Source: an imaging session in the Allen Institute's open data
# A thin band of visual cortex signals fast motion while the cells around it go quiet

When stripes swept very quickly across this mouse's view, a small column of its primary visual cortex became less active at most depths than it was in front of a blank screen. One depth was different. At 242 µm below the surface, 43% of neurons were excited by the fast stripes, often strongly and mainly in one direction. About 70 µm higher the figure was 10%. About 50 µm lower it was 7%, and three quarters of the cells there were suppressed.

The same column of tissue also had two ways of receiving a stimulus. While the mouse ran, a faint grating raised its activity smoothly. While the mouse sat still, gratings lowered its activity and set it pulsing three to five times a second. Through these changes of state, the cells' preferred directions barely moved.

## The circuit and the experiment

Primary visual cortex receives signals from the eye through the thalamus, mainly in layer 4. Layer 4 drives layers 2/3 above it, and layer 5 below sends much of the output to the rest of the brain. Inhibitory cells restrain each stage, and the animal's state adjusts them all.

The mouse, a seven-month-old female, carried the fast calcium indicator jGCaMP8s, concentrated in the cell bodies of both excitatory and inhibitory neurons. A two-photon microscope followed 3,466 neurons for about an hour in eight stacked planes, each 400 µm square and 50 to 374 µm deep. Activity is given as ΔF/F, the percentage change in a cell's fluorescence.

Layers can only be estimated. The sparse top plane looks like layer 1, and 89 to 174 µm like layers 2/3. The planes at 242 and 293 µm probably cover the bottom of layer 3 and layer 4. Cell bodies are larger at 333 and 374 µm, which may reach layer 5.

The mouse watched passively, without task or reward. It saw 1,092 two-second gratings drifting in eight directions, 28 blank trials, and six minutes of grey screen halfway through. Two blocks varied contrast from 5% to 80%. Two others varied drift rate from 1 to 15 cycles per second (Hz), or 25 to 375 degrees per second. Stripe width never changed, so faster motion always meant faster flicker too.

The mouse ran on 57% of trials, typically at 36 cm/s, and was still on 38%. It ran almost throughout the first block and seldom in the last. The effects of running described here include any changes in arousal or eye movement that came with it.

The basic picture was the familiar one. Some grating excited 57% of the cells, judged on trials not used to choose it, and most of them favoured slow drift. Orientation preferences were intermingled, with no map.

## One depth keeps up with fast motion

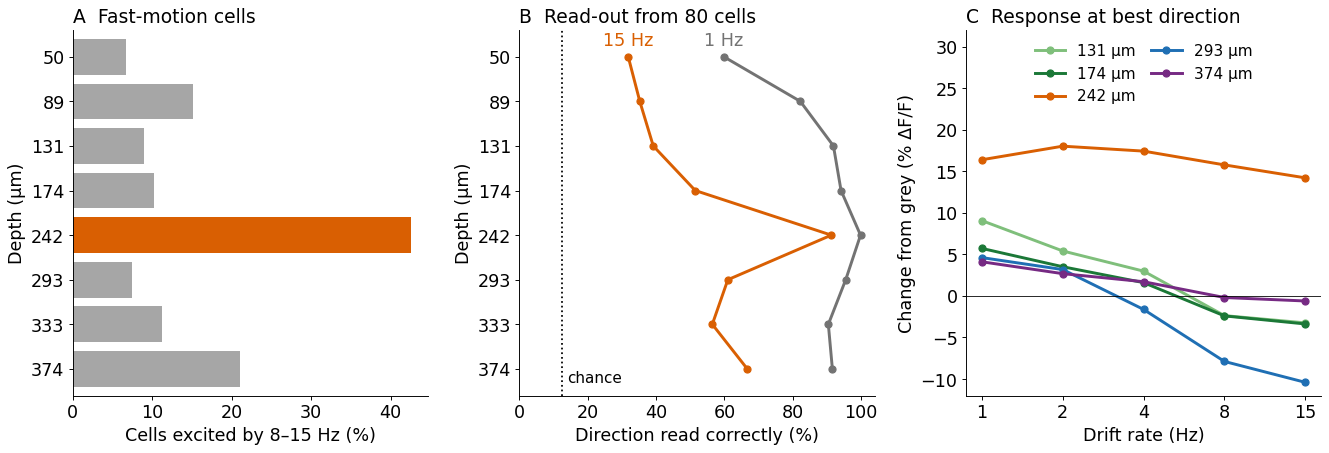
Gratings at 8 and 15 Hz excited 240 of the 563 cells at 242 µm, against 7% to 21% of cells at the other depths (panel A). Strong responses were even more concentrated. In the whole column, 146 cells answered fast motion with more than 30% ΔF/F, and 117 of them lay in this plane, which held only a sixth of the population.

The band was also the most responsive depth for slow gratings, which excited 65% of its cells and at most half elsewhere. At each cell's best direction, its mean activity rose 16 points of ΔF/F above grey at 1 Hz and 14 points at 15 Hz. A vigorous minority carried the fast response, for the median cell gained 11 points at 1 Hz and only about one at 15 Hz. At 174 and 293 µm the mean sank below grey as drift quickened (panel C). Eighty cells from the band identified the direction of a 15 Hz grating on 91% of trials. Eighty cells from any other depth managed 32% to 67%, where chance is 12.5% (panel B).

The band also distinguished forwards from backwards, a property it shared with the plane below. At their best grating of any speed, 59% of excited cells at 242 µm were at least three times more active for one direction than for its opposite. The share was 45% at 293 µm, a third or less in layers 2/3 and 8% at the deepest plane. This ordering held among cells of similar response size. For fast gratings alone, the share was 45% in the band and about 40% among the few cells excited at 293 µm.

The band appeared in all four quarters of the field, early and late, and during both running (41% of cells) and stillness (43%). Its cells were about as bright as those just below. It was missing from the 174 µm plane, which was scanned at the same instant, so stray screen light and brain movement are poor explanations. Only one plane sampled it, and its neighbours limit its thickness to less than about 120 µm.

Earlier imaging found that responses strengthen and grow more direction selective from layer 2 down to layer 4 (O'Herron and colleagues, 2020). Here both trends peaked at 242 µm, and selectivity fell away more gradually than strength. One possible reason is that the band receives strong direct input from the thalamus, which follows faster drift than most of cortex does. No connections were traced, and such input would have to be narrowly targeted, since the suppressed plane at 293 µm probably lies in layer 4.

A minority of the band's cells changed their preference with speed. Of 148 fast-motion cells with a clear direction preference at both slow and fast drift, 27 (18%) preferred opposite directions at the two speeds. Reversals found in one half of the session recurred in the other at least 90% of the time. Layer 4 cells are known to derive direction from neighbouring thalamic inputs with different time courses (Lien and Scanziani, 2018). A timing difference that favours one direction at slow drift can favour the other when the cycle becomes short, which may be what happens here.

## Elsewhere, fast motion turns ongoing activity down

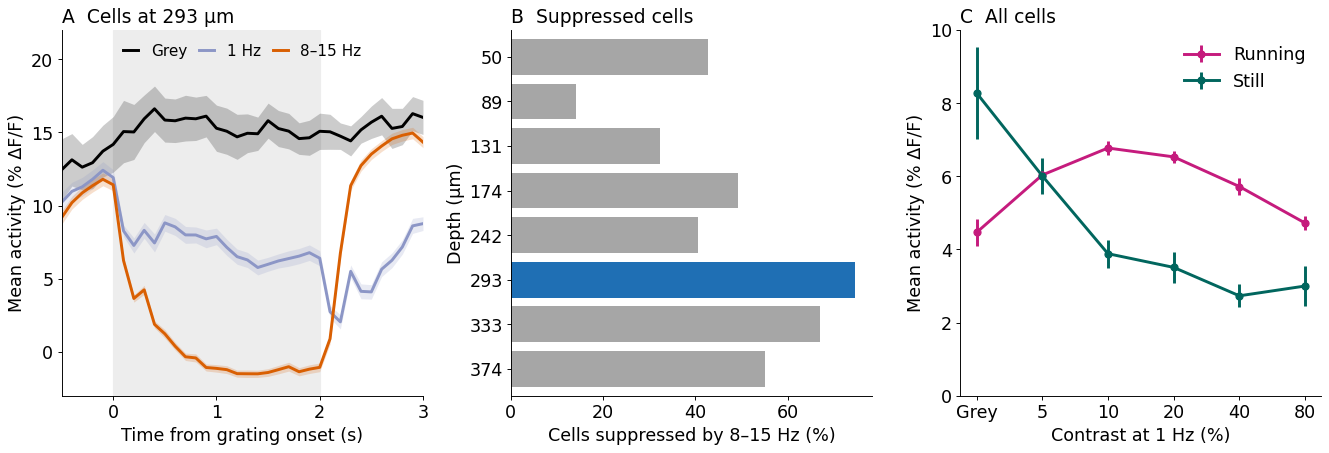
A grey screen did not leave this cortex silent. Cells at 293 µm were the most active on grey, and fast gratings brought their mean from about 15% ΔF/F to roughly zero. Half of the fall came within about 0.2 seconds, and activity recovered within a second of the grating's end (panel A).

Averaged over directions, fast gratings suppressed 47% of all cells and raised only 7%. Suppression reached 75% of cells at 293 µm but just 14% at 89 µm (panel B). Even in the fast-motion band, 41% were suppressed, so that depth mixes two very different kinds of response. Slow, high-contrast gratings were more evenly balanced, suppressing 24% of the column and raising 20%.

The activity on grey was more than a rebound from the preceding grating. During running, cells were about as bright in the six-minute grey period as on brief blank trials, and 94% of those at 293 µm were dimmer during fast gratings than in that long pause. The mouse tended to slow down for fast gratings, but suppression persisted when it kept running. Cell bodies dimmed about twice as much as the neuropil, the mesh of fibres around them. The exact share of cells is less certain than the effect: a measure based on inferred firing gives 30% overall and 55% at 293 µm.

One plausible mechanism is that fast gratings recruit inhibitory cells, through the thalamus or through the band itself, while giving most excitatory cells little drive in return. The thalamus might instead withdraw a steady input, and calcium signals cannot separate these possibilities. Either way, fast motion is represented by a small set of very active cells against a lowered background.

## Running reverses what a faint grating does

Whether a slow grating added activity or removed it depended on behaviour (panel C above). In the running mouse, mean activity rose from 4.5% ΔF/F on grey to 6.8% at 10% contrast. In the still mouse, it fell from 8.3% to 3.9%. The grey values rest on only ten and four trials. The gap between states during gratings is much better sampled, and it held within a single block.

More contrast did not bring more activity overall. Even during running, the mean peaked at 10% contrast and was back to 4.7% at the highest. Averaged over directions, 44% of cells declined with contrast and 20% increased. Higher contrast instead sharpened the pattern. Between 10% and 80% contrast, tuned cells in the running mouse rose from about 16% to 19% ΔF/F at their preferred direction and fell from 5% to 3% at the perpendicular one.

Running roughly doubled the response to the preferred direction, from 10% to 20% ΔF/F at high contrast, as is well established (Niell and Stryker, 2010). The gain was smaller for the faintest gratings, about 1.4-fold at 5% contrast, where the column's mean activity was the same in both states.

Other work offers a partial mechanism. Inhibitory VIP cells, which favour running and low contrast, restrain the somatostatin cells that favour high contrast and inhibit excitatory neurons (Millman and colleagues, 2020). Such a circuit could explain why total activity during running peaks at low contrast, though it accounts less readily for the large gain at high contrast. Neither cell type was identified here.

## In the still mouse, gratings set the column ringing

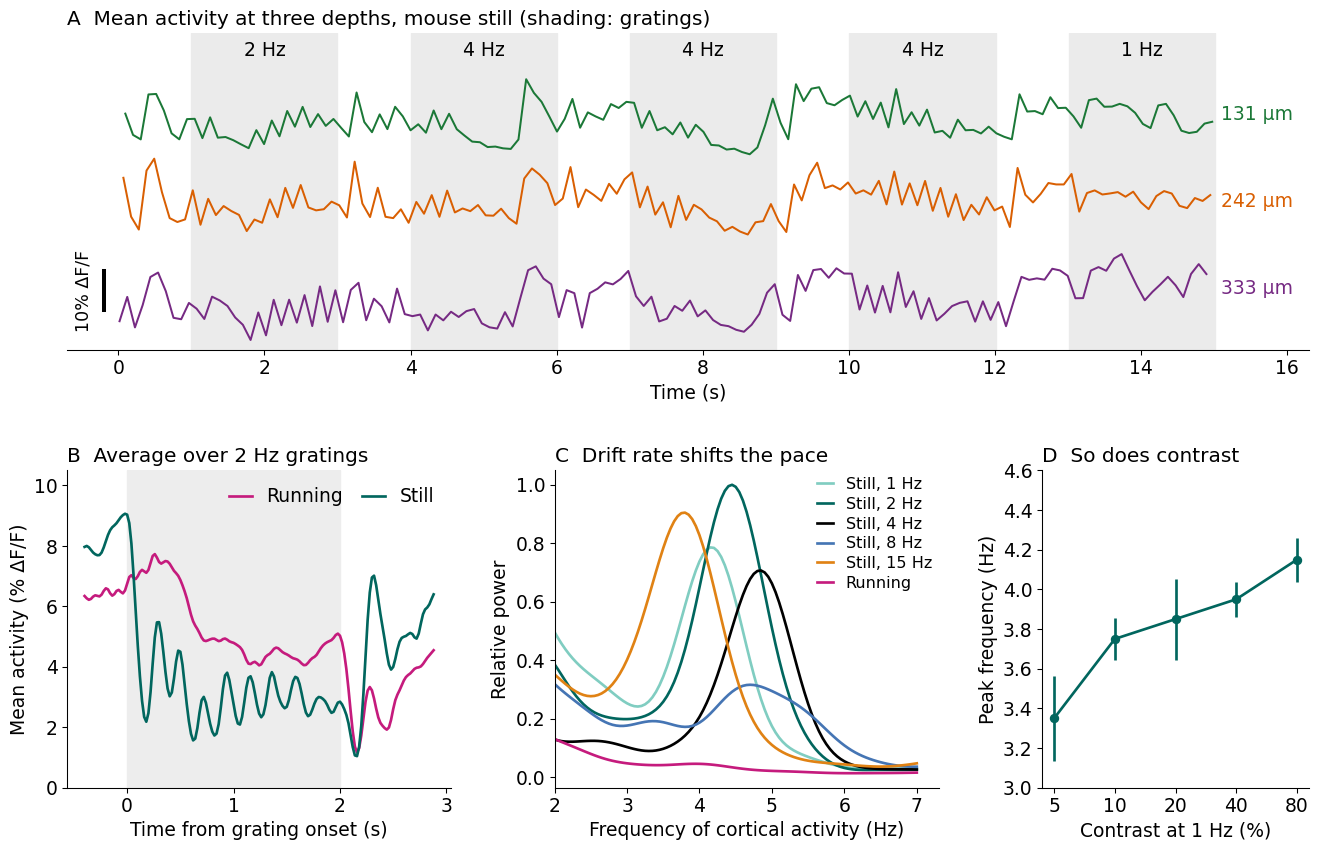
When the mouse was still, a grating made activity drop to a trough after about 0.2 seconds, rebound, and drop again. The depths pulsed together, visibly so on single trials (panel A). With 2 Hz gratings the timing was repeatable enough for eight cycles to survive averaging (panel B).

These rapid fluctuations measured 1.8% ΔF/F in the still mouse and 0.6% in the running mouse. On 89% of still grating trials they exceeded a level reached on only 5% of running trials. Stillness alone was not enough: on the ten still blank trials they were typically 0.6%. They also grew as rest went on, from 1.1% within three seconds of stopping to 2.0% after two minutes. This suggests a dependence on falling arousal, although pupil size was not available to confirm it.

The rhythm did not copy the stimulus, but the stimulus nudged its pace. Gratings drifting at 1, 2 and 4 Hz produced peaks near 4.2, 4.5 and 4.85 Hz (panel C), and the same ordering appeared in two blocks half an hour apart. The trend broke at faster drift: 8 Hz gratings gave a weak, broad peak near 4.7 Hz, and 15 Hz gratings a strong one at 3.8 Hz. Contrast mattered too, quickening the rhythm from about 3.4 Hz for the faintest gratings to 4.2 Hz for the strongest (panel D). This suggests a circuit with its own natural period, which stronger input can shorten. The frequencies lie near the sampling limit of one plane and can be resolved because pairs of planes were scanned in sequence.

Nearly every cell carried some of the rhythm, and part of that could be neuropil signal. However, it was larger in the cell body than in the surroundings for 97% of cells. It was also about three times larger when a cell saw its preferred direction than when it saw the perpendicular one, which tissue movement would not explain. The rhythm therefore seems to chop each cell's own response into pulses. It left the message readable: for slow and medium gratings of at least 20% contrast, the population gave the right direction on every strongly rhythmic trial.

Visually evoked 3–5 Hz oscillations are known from electrical recordings in mice (Einstein and colleagues, 2017). They have been tied to the loop between thalamus and cortex (Nestvogel and McCormick, 2022), and also to cortical changes that come with stimulus familiarity (Gao and colleagues, 2021). Alternating inhibition and rebound in either circuit could produce them. One session cannot say whether experience contributed. Some earlier work found the rhythm in moving mice too, whereas here running nearly abolished it, leaving mainly a brief dip and rebound when a slow grating ended.

## Behaviour divides upper cells from deep cells

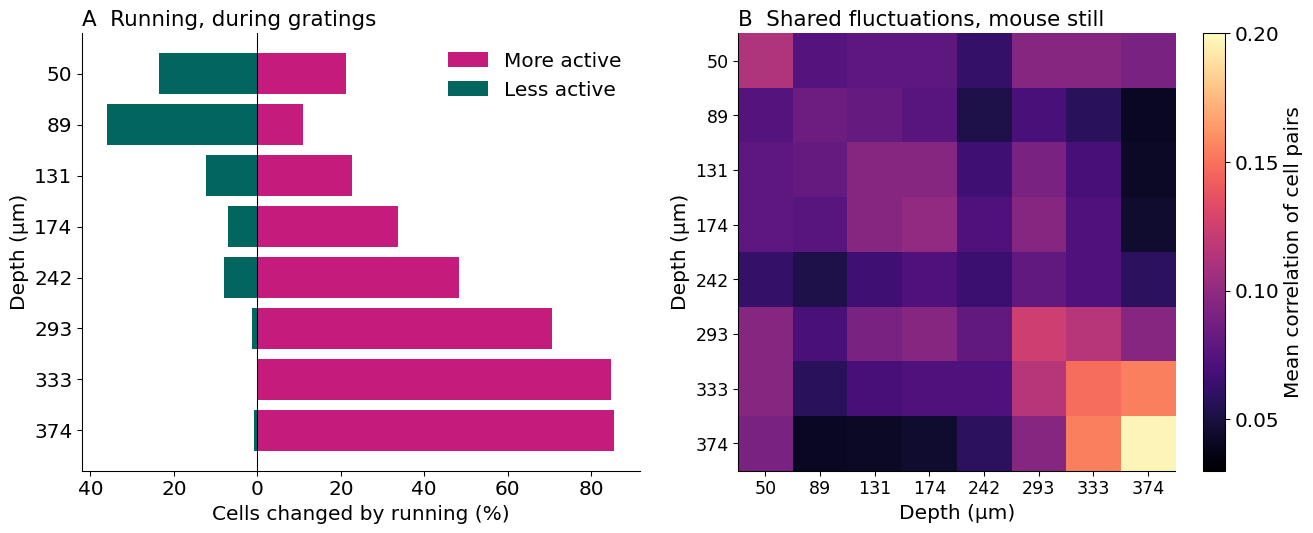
Running did not lift all cells alike. For the same gratings in the same block, it raised activity in 48% of cells and lowered it in 10%, and depth largely set the sign (panel A). At 89 µm, suppressed cells outnumbered enhanced ones, 36% to 11%. By 174 µm the balance had turned, with 7% suppressed and 34% enhanced. In the two deepest planes about 85% were enhanced and at most 1% suppressed.

Each cell's change was repeatable for the same stimuli, correlating at 0.89 between the two drift-rate blocks half an hour apart, though at only about 0.5 between drift-rate and contrast blocks. Well-driven cells at 89 µm did still gain at their preferred direction, but only 1.3-fold, against 2.1-fold at 374 µm.

The neuropil showed the same gradient, and subtracting it in full lowers the deep share to about 70%. A simple shift of focus during running is unlikely, because the deep cells changed sign with the stimulus: running made them brighter during gratings and slightly dimmer on the few blank trials. A reasonable guess is that deeper cells inherit stronger thalamic drive during running, while in the uppermost cells added inhibition outweighs it.

Depth also organised which cells fluctuated together. Across repeats of one stimulus, the average pair of cells correlated at 0.04 during running and 0.08 during stillness. In the still mouse the largest shared pattern moved almost all cells in the same direction and accounted for 10% of the variability. The second, accounting for 5%, set layers 2/3 against the deepest cells, and it appeared both early and late in the session.

Pairs at 374 µm correlated at 0.20 with each other but only about 0.04 with cells in layers 2/3 (panel B). Subtracting the neuropil in full more than halves these correlations but leaves the division intact. The division tracked the rhythm. On strongly rhythmic trials the upper planes were more active and the deepest plane less so, with correlations of about +0.4 and −0.4. Perhaps the pauses cost steadily firing deep cells more than the rebounds return, while sparsely firing upper cells gain from the rebounds. The fast-motion depth was the most independent, with a correlation of 0.06 among its own cells, as might be expected of cells governed mainly by the stimulus.

Shared preference added a weaker grouping. During running, cells preferring the same direction correlated at 0.048, against 0.034 for perpendicular preferences. The difference held across planes, and a trace of it remained on the grey screen. This fits the known tendency of similarly tuned cells to connect (Ko and colleagues, 2011), though common input would do the same.

## Preferences hold while the state changes

Among 2,514 cells whose activity depended on direction in the first block, 68% had the same best direction 34 minutes later, comparing running with running. Another 10% moved to an adjacent direction and 11% to the opposite one. Most of this apparent change was trial-to-trial noise, since two random halves of the same trials agreed for only 71% of cells. The median shift in preferred orientation was 7 degrees, against 5 degrees from noise alone, which leaves room for a little true drift.

Stillness made preferences noisier but scarcely moved them. In smaller, equal samples of trials, a cell's best direction agreed 58% of the time within running, 47% within stillness and 44% between the two states.

The population was steadier than its members. Activity patterns from the first block, when the mouse ran almost constantly, identified direction on 155 of 156 later trials of at least 20% contrast. They also identified all 43 slow gratings shown during stillness in the final block.

The simplest reading is that stable wiring sets what each cell prefers, while the animal's state sets how strongly it responds and whether it does so smoothly or in pulses. All of this comes from one column in one mouse. If the fast-motion band proves general, it means that two recordings made only 50 µm apart in depth could give opposite accounts of how visual cortex treats rapid movement.

